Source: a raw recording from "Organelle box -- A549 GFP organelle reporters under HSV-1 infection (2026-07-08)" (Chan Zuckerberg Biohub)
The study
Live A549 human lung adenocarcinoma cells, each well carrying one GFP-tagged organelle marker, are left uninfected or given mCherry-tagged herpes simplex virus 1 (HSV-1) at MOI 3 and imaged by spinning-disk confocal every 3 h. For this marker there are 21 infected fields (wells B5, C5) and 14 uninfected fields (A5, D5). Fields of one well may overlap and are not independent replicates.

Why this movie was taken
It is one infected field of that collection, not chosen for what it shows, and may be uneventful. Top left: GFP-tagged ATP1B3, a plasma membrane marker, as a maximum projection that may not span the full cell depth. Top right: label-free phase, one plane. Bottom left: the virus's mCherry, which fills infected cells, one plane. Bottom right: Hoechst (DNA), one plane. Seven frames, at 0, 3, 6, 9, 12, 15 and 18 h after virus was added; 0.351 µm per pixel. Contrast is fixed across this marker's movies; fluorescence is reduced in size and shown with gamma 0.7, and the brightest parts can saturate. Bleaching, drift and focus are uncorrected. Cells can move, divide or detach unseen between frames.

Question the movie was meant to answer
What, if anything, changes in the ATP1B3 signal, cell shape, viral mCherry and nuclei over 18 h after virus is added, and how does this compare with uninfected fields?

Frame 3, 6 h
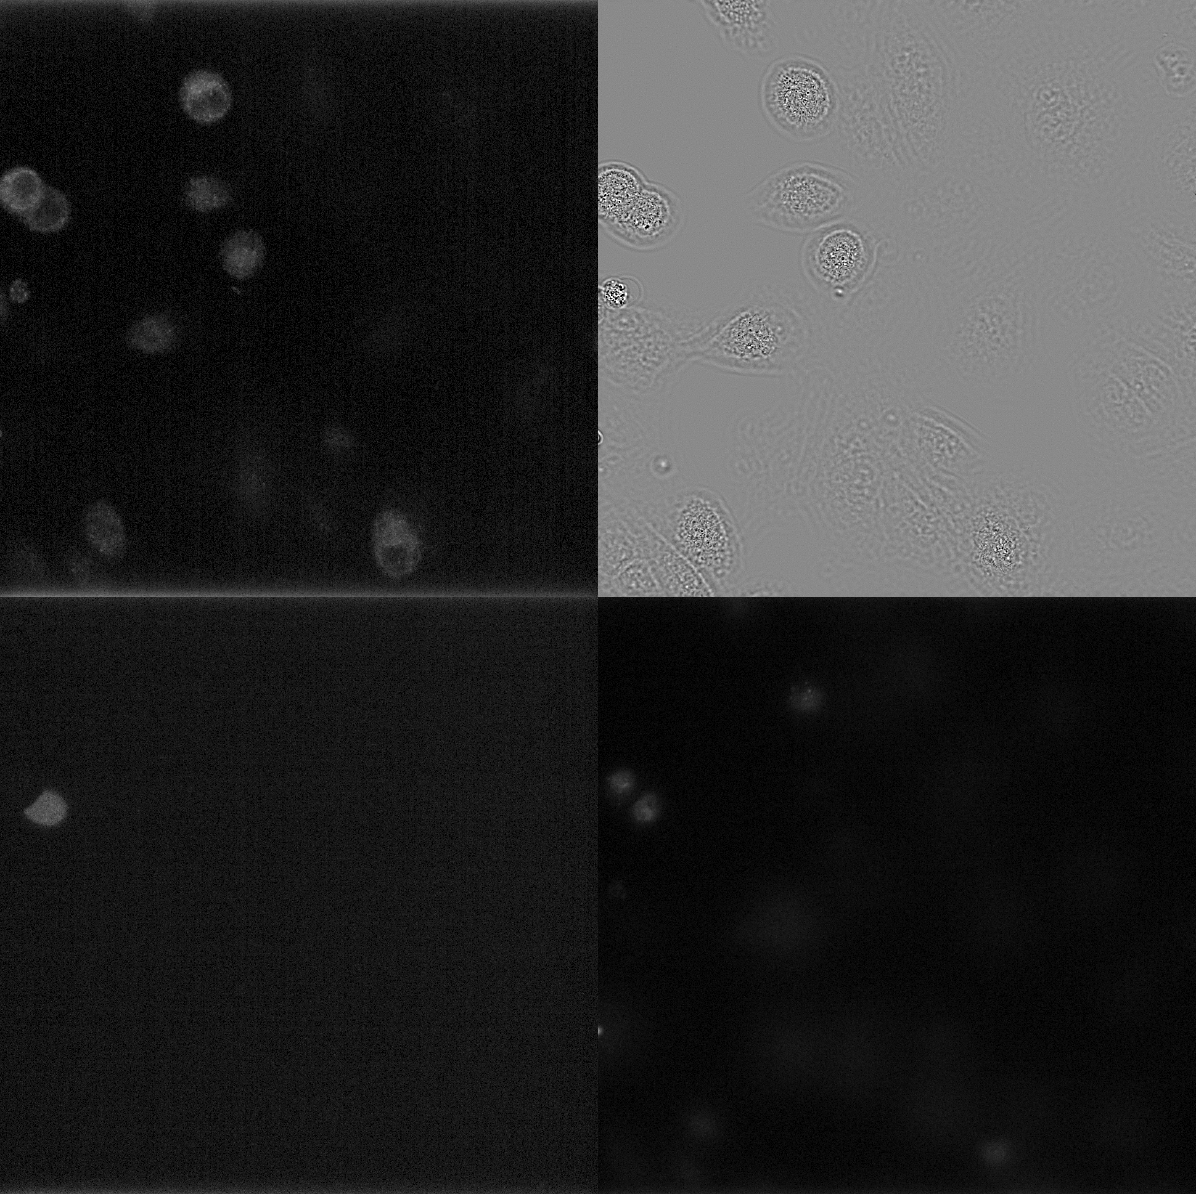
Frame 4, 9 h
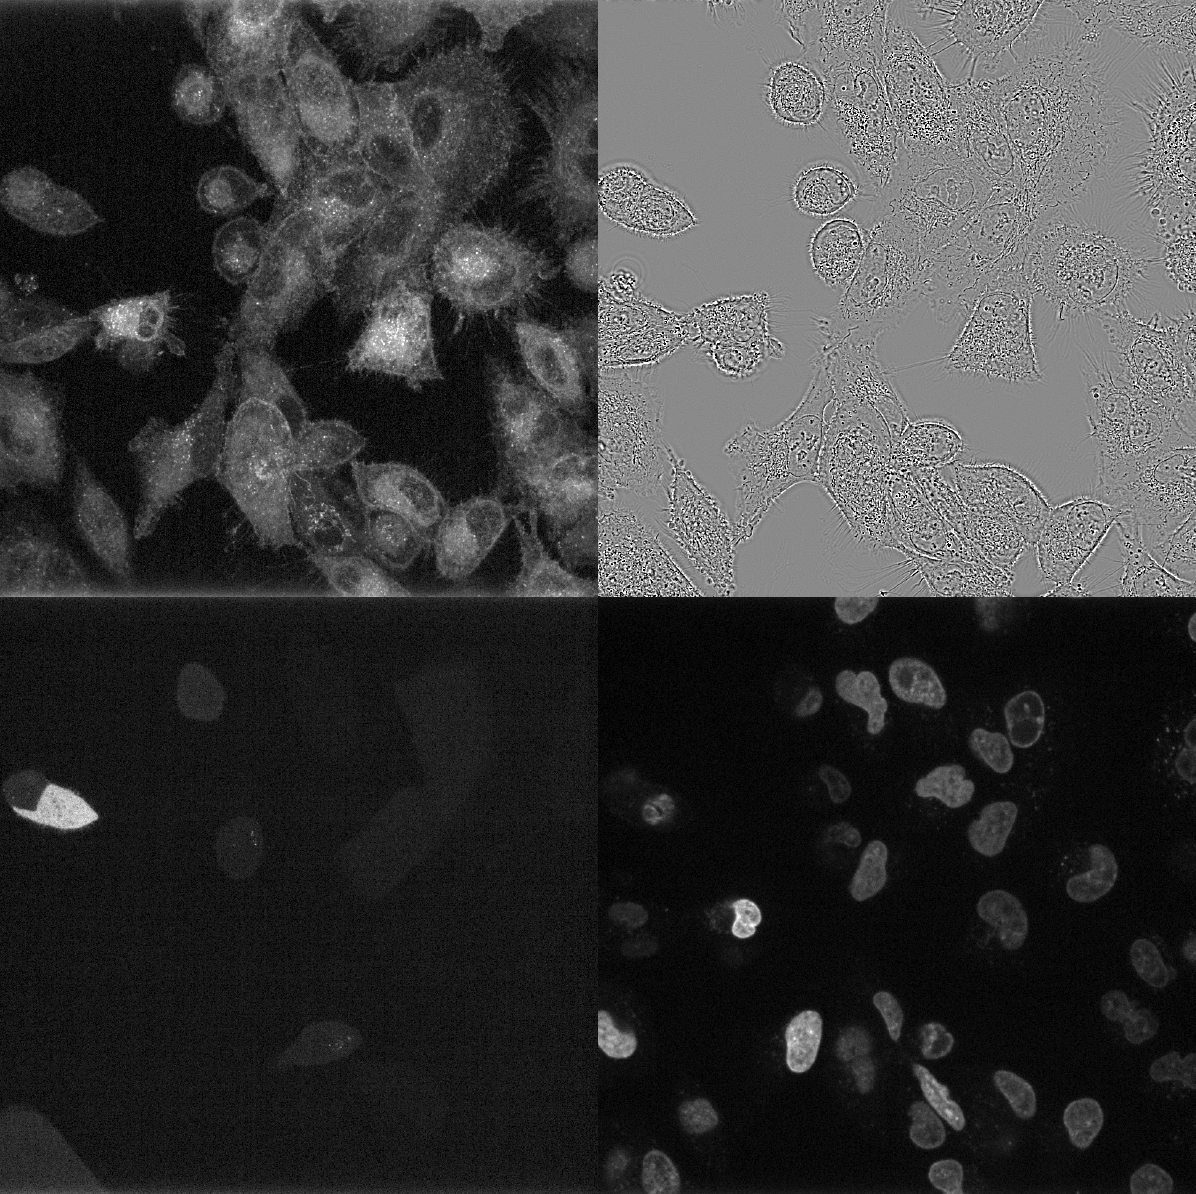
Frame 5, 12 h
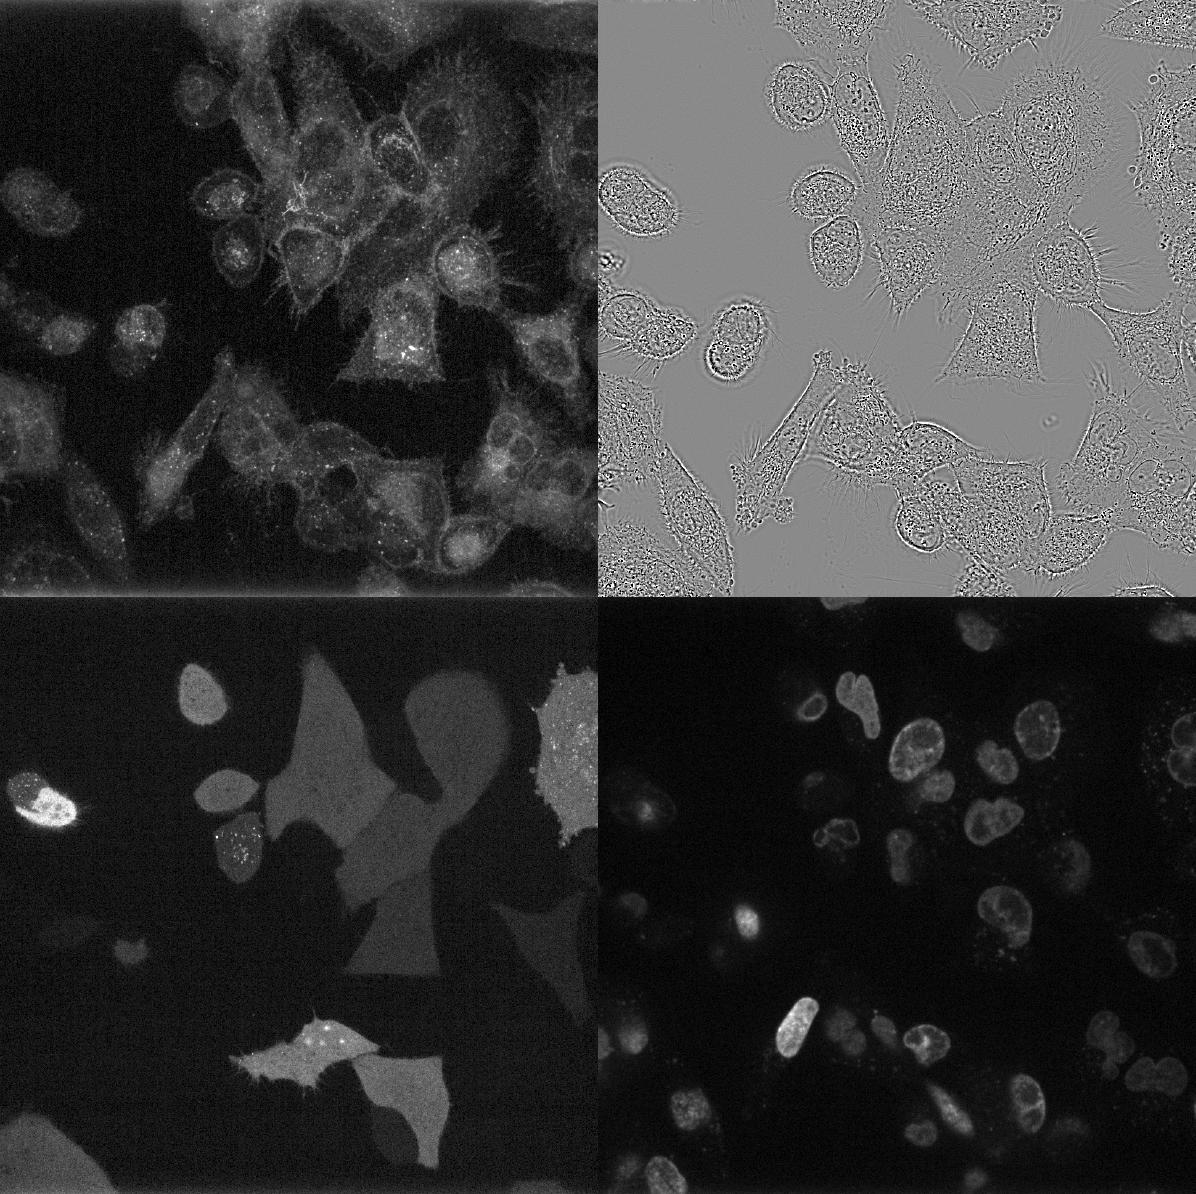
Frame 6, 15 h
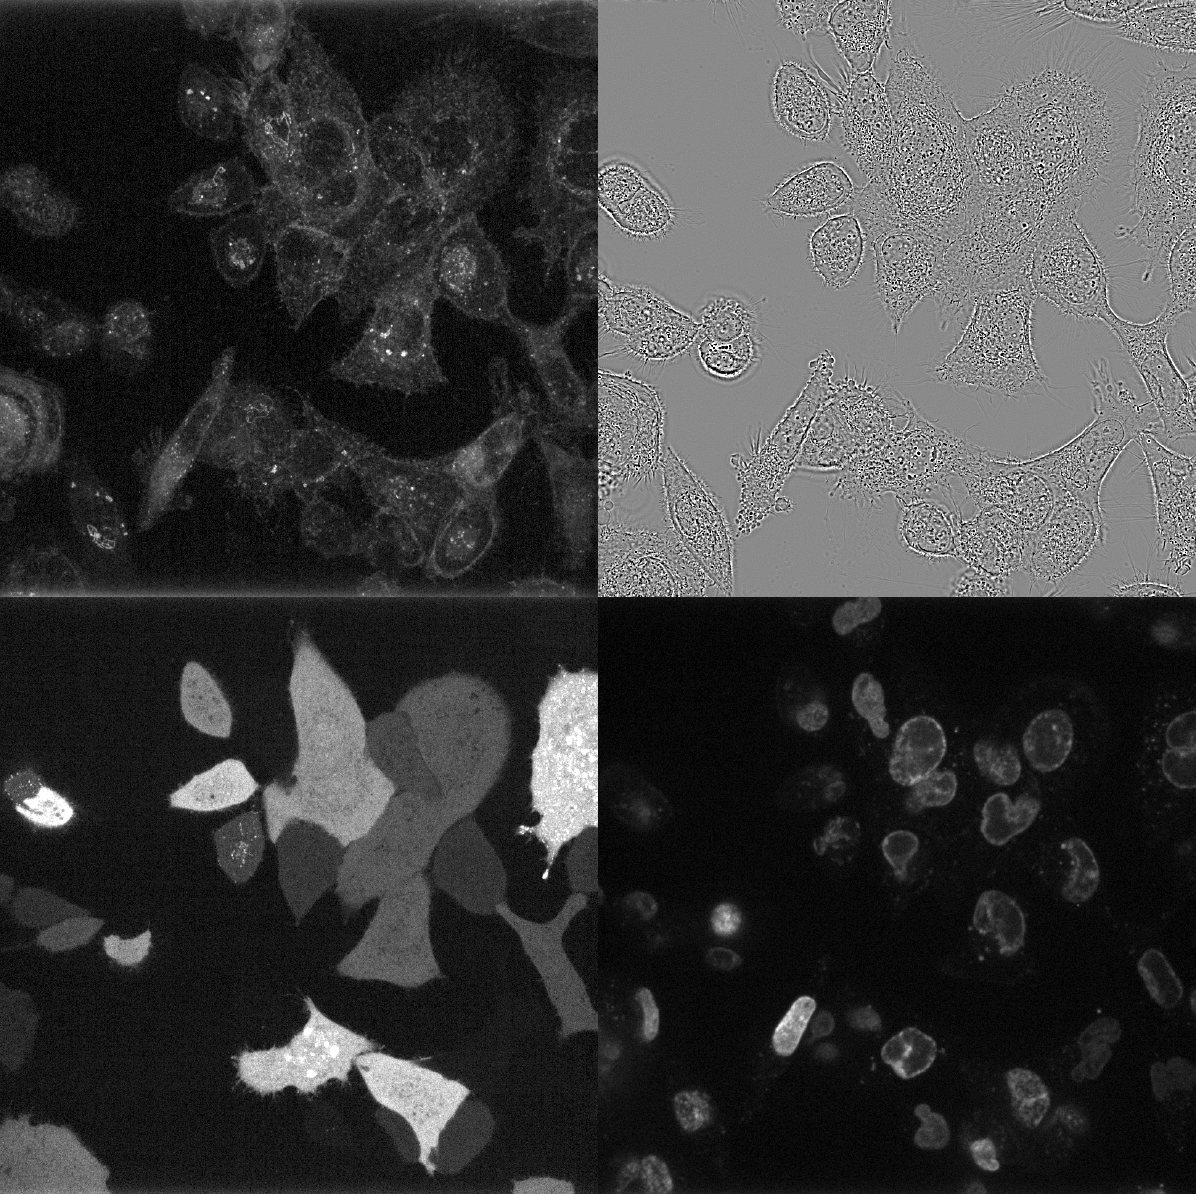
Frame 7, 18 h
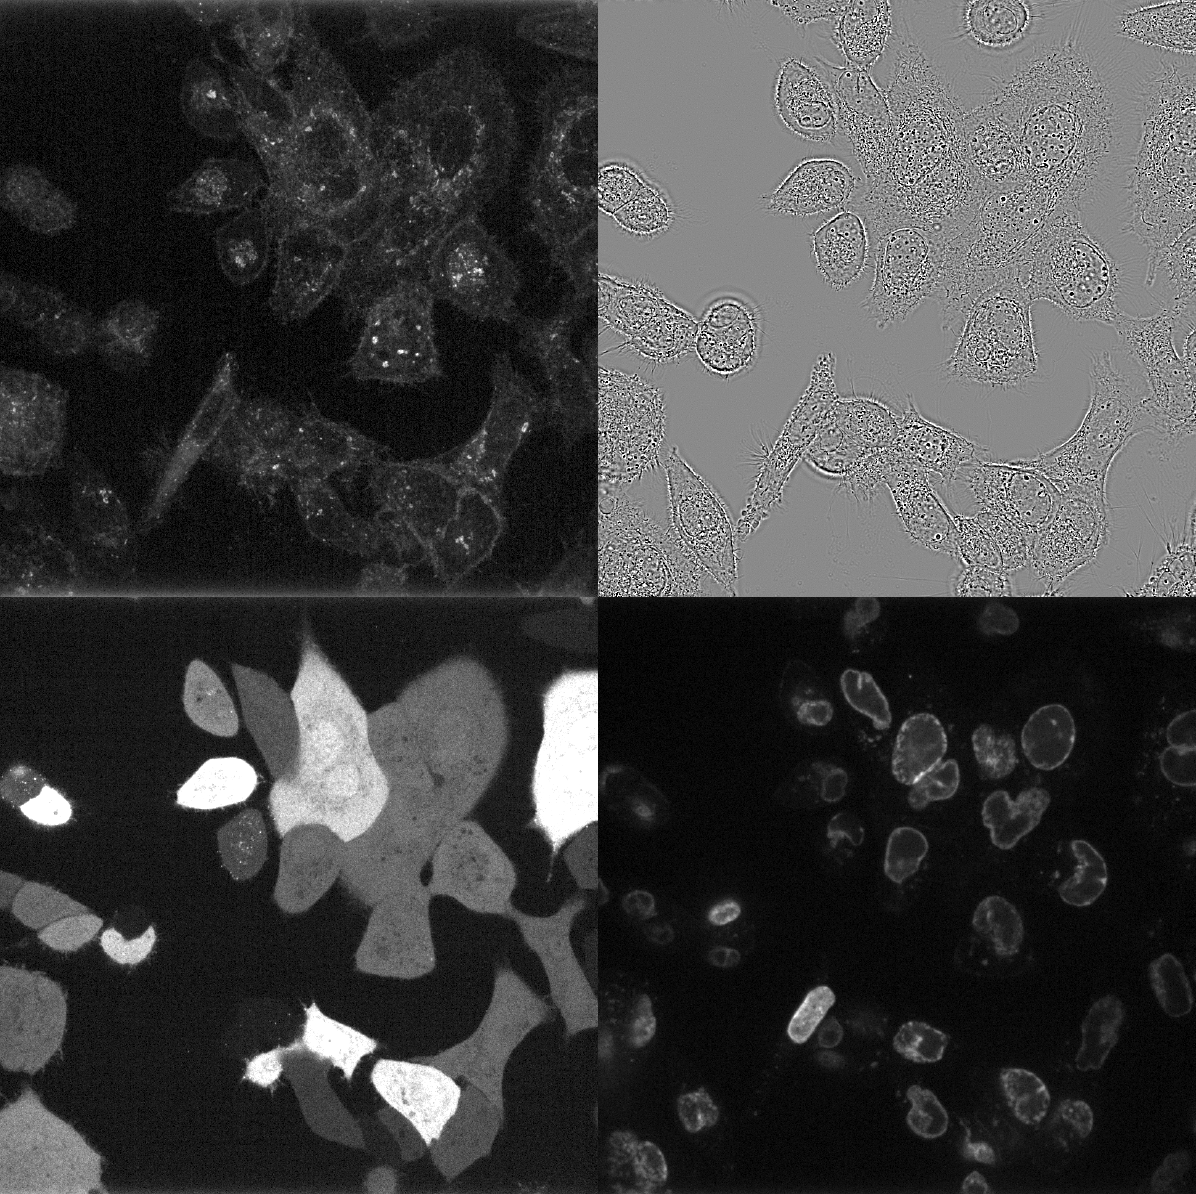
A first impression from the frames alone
A few large ATP1B3 bodies form, persist and enlarge while surface ATP1B3 fades. Seen: at 9 h this cell is broadly ATP1B3-bright; at 12 h it has a few bright spots near the nucleus, and at 15-18 h several discrete spots lie around the nuclear region, larger at 18 h, while the cell body and edges dim. Its mCherry is positive but moderate. Inference: pump subunit may be concentrating in late endosomes, lysosomes, fragmented Golgi or viral assembly membranes. These bodies are coarser than the puncta elsewhere, so this may be a distinct fate.

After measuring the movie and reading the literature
Fading sodium-pump marker gathers in few perinuclear bodies
By 18 hours after herpes simplex virus was added, the diffuse signal of a tagged sodium-pump protein had faded, and bright compact bodies stood out near about half of the nuclei in infected wells (30 of 57, against 10 of 54 in uninfected wells); what the bodies are was not tested.

What cannot be said comes first. The bodies' identity and where their protein came from are untested, since there is no lysosome, Golgi or viral glycoprotein marker and no unlabelled infected control. In the cell named by the first reader, formation after 9 h failed its test: its own 18 h bodies, pasted into its bright 9 h cytoplasm, were recovered in only 17 of 60 trials.

What is seen is still substantial. That cell's diffuse ATP1B3 falls from 0.51 at 9 h to 0.095 at 18 h, while compact bodies beside its nucleus stay near the display ceiling at 12, 15 and 18 h. The largest measures 43, 62, 48 px, so steady enlargement is not supported; there are fewer bodies at 18 h. Seven bodies elsewhere in the field are larger, so this is not a distinct fate.

At 18 h, 30 of 57 nuclei in three infected movies had a strong body nearby, against 10 of 54 in two uninfected movies; in infected wells, 26 of 42 with clear viral mCherry and 4 of 15 without. At 0 h, before viral mCherry, 20 of 51 already had one, then 13 of 63 at 9 h, so bodies are not unique to infection. At matched background (0.10-0.15) density rises from 2.8 to 65.5 per 100,000 px between 9 and 18 h in infected movies and stays at 2.3 to 2.6 in uninfected ones. All three infected movies, from two wells, rise. A looser whole-foreground count showed no difference, because bright-cell texture passes it.

Could the display create this? A maximum projection hides bodies under bright cytoplasm and merges heights, so unmasking contributes; matched bins make it unlikely to be everything, though dim pixels at 9 h and 18 h may be different cell regions. Saturation limits brightness and size readings. Uninfected fields barely fade, which argues against bleaching.

The bodies partly overlap cytoplasmic Hoechst spots: 37 of 81 extranuclear bodies at 18 h, against 17 of 80 uninfected. Over half do not, Hoechst is one plane, and in an uninfected binucleate cell the two sets lie mostly side by side. I infer late endosomes or lysosomes at about 60%; Golgi or envelopment membranes, DNA-containing bodies and autofluorescence remain open.

There is no source paper. The nearest work opened, PMC7948757, shows endosomes and lysosomes gathering beside the nucleus and Golgi fragmentation in HSV-1-infected fibroblasts. What is left as new is ATP1B3 in such bodies and the partial Hoechst overlap, in A549 cells. This is a modest new case of a known kind.

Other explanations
1. Pure unmasking of existing bodies as diffuse signal fades: sufficient for the named cell (17/60 recovered at 9 h), but unlikely (about 15%) as the whole population effect, because density rises at matched background in 3 of 3 infected and 0 of 2 uninfected movies. A partial role is likely. 2. Fragmented Golgi/TGN or viral envelopment membranes (about 25%): GFP tangles and tubules occur in neighbours at 12-15 h and Golgi fragmentation is published; Hoechst overlap is not expected of Golgi, but over half of bodies lack it. Untested: glycoprotein and Golgi markers. 3. Degradative bodies holding nuclear or cytoplasmic DNA (about 15%): some abut the nucleus with Hoechst; dye trapped in acidic lysosomes looks the same. 4. Autofluorescent granules (about 12%): variable Hoechst/GFP ratio allows it; no mCherry enrichment at bodies (0.210 vs 0.207, 0.206 vs 0.200, 0.197 vs 0.216 at 15 h) argues weakly against. Needs unlabelled infected cells. 5. GFP-to-Hoechst bleed-through (<3%): ratios vary and overlap at 0 h is 14%/13% although GFP is brightest. 6. Bleaching or focus (<5%): uninfected foreground 0.222 to 0.198 and 0.167 to 0.174 from 9 to 18 h, against 0.151 to 0.076, 0.145 to 0.079, 0.127 to 0.079 infected. 7. Distinct fate of this one cell (<5%). Percentages overlap where mechanisms can coexist.

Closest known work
NEAREST, opened: PMC7948757, HSV-1 dual reporter in fibroblasts; early endosomes and lysosomes gather beside the nucleus near gC-rich membranes, then Golgi fragmentation spreads membranes late. Same: endolysosomal and Golgi remodelling. Differs, and left as new: A549 cells, ATP1B3-GFP as cargo, and its partial overlap with Hoechst spots; only excerpts were read. PMC7539533 (opened): HSV-1 proteomics, host shutoff and pUL56-dependent surface loss; passages returned did not name ATP1B3, tables unavailable. PMC13644772 (opened): HSV-1 removes voltage-gated ion channels from neuronal plasma membrane, proposed endocytosis and lysosomal route; different proteins and cells. PMC9262197 (opened): more juxtanuclear vesicles and Golgi dispersal in HSV-1-infected U2OS; no surface-pump marker in passages read. PMC13506004 (not opened, abstract): nuclear DNA blebs into cytoplasm early in HSV-1 infection. PMC6121263, PMC11360054 (not opened): Na,K-ATPase inhibition as antiviral. PMC8262985 (not opened): HSV-1 uses recycling endocytic membranes for its envelope.

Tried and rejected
Counting bodies over all foreground did not separate groups: 42, 34, 65 per 1e5 px infected and 40, 39 uninfected at 18 h, because texture and edges of bright cells pass the threshold. It goes against a simple count claim; a stricter threshold with background limits and narrow matched bins does separate them. Low-background density is also high at 0 h in infected movies (15-34 per 1e5; 35 in the 0.05-0.10 bin but on 2 bodies in 5,739 px). One infected movie (B5_0) had only 0.10 Hoechst-positive bodies at 15 h (n=10), and uninfected A5_0 reached 0.23 at 18 h. Peak/background ratios were not used for group claims. A check gave no output, a check had a syntax error. The 9 h spot list in a check was mostly texture. Single-body tracking was rejected as not identifiable; A5_1 as out of focus.

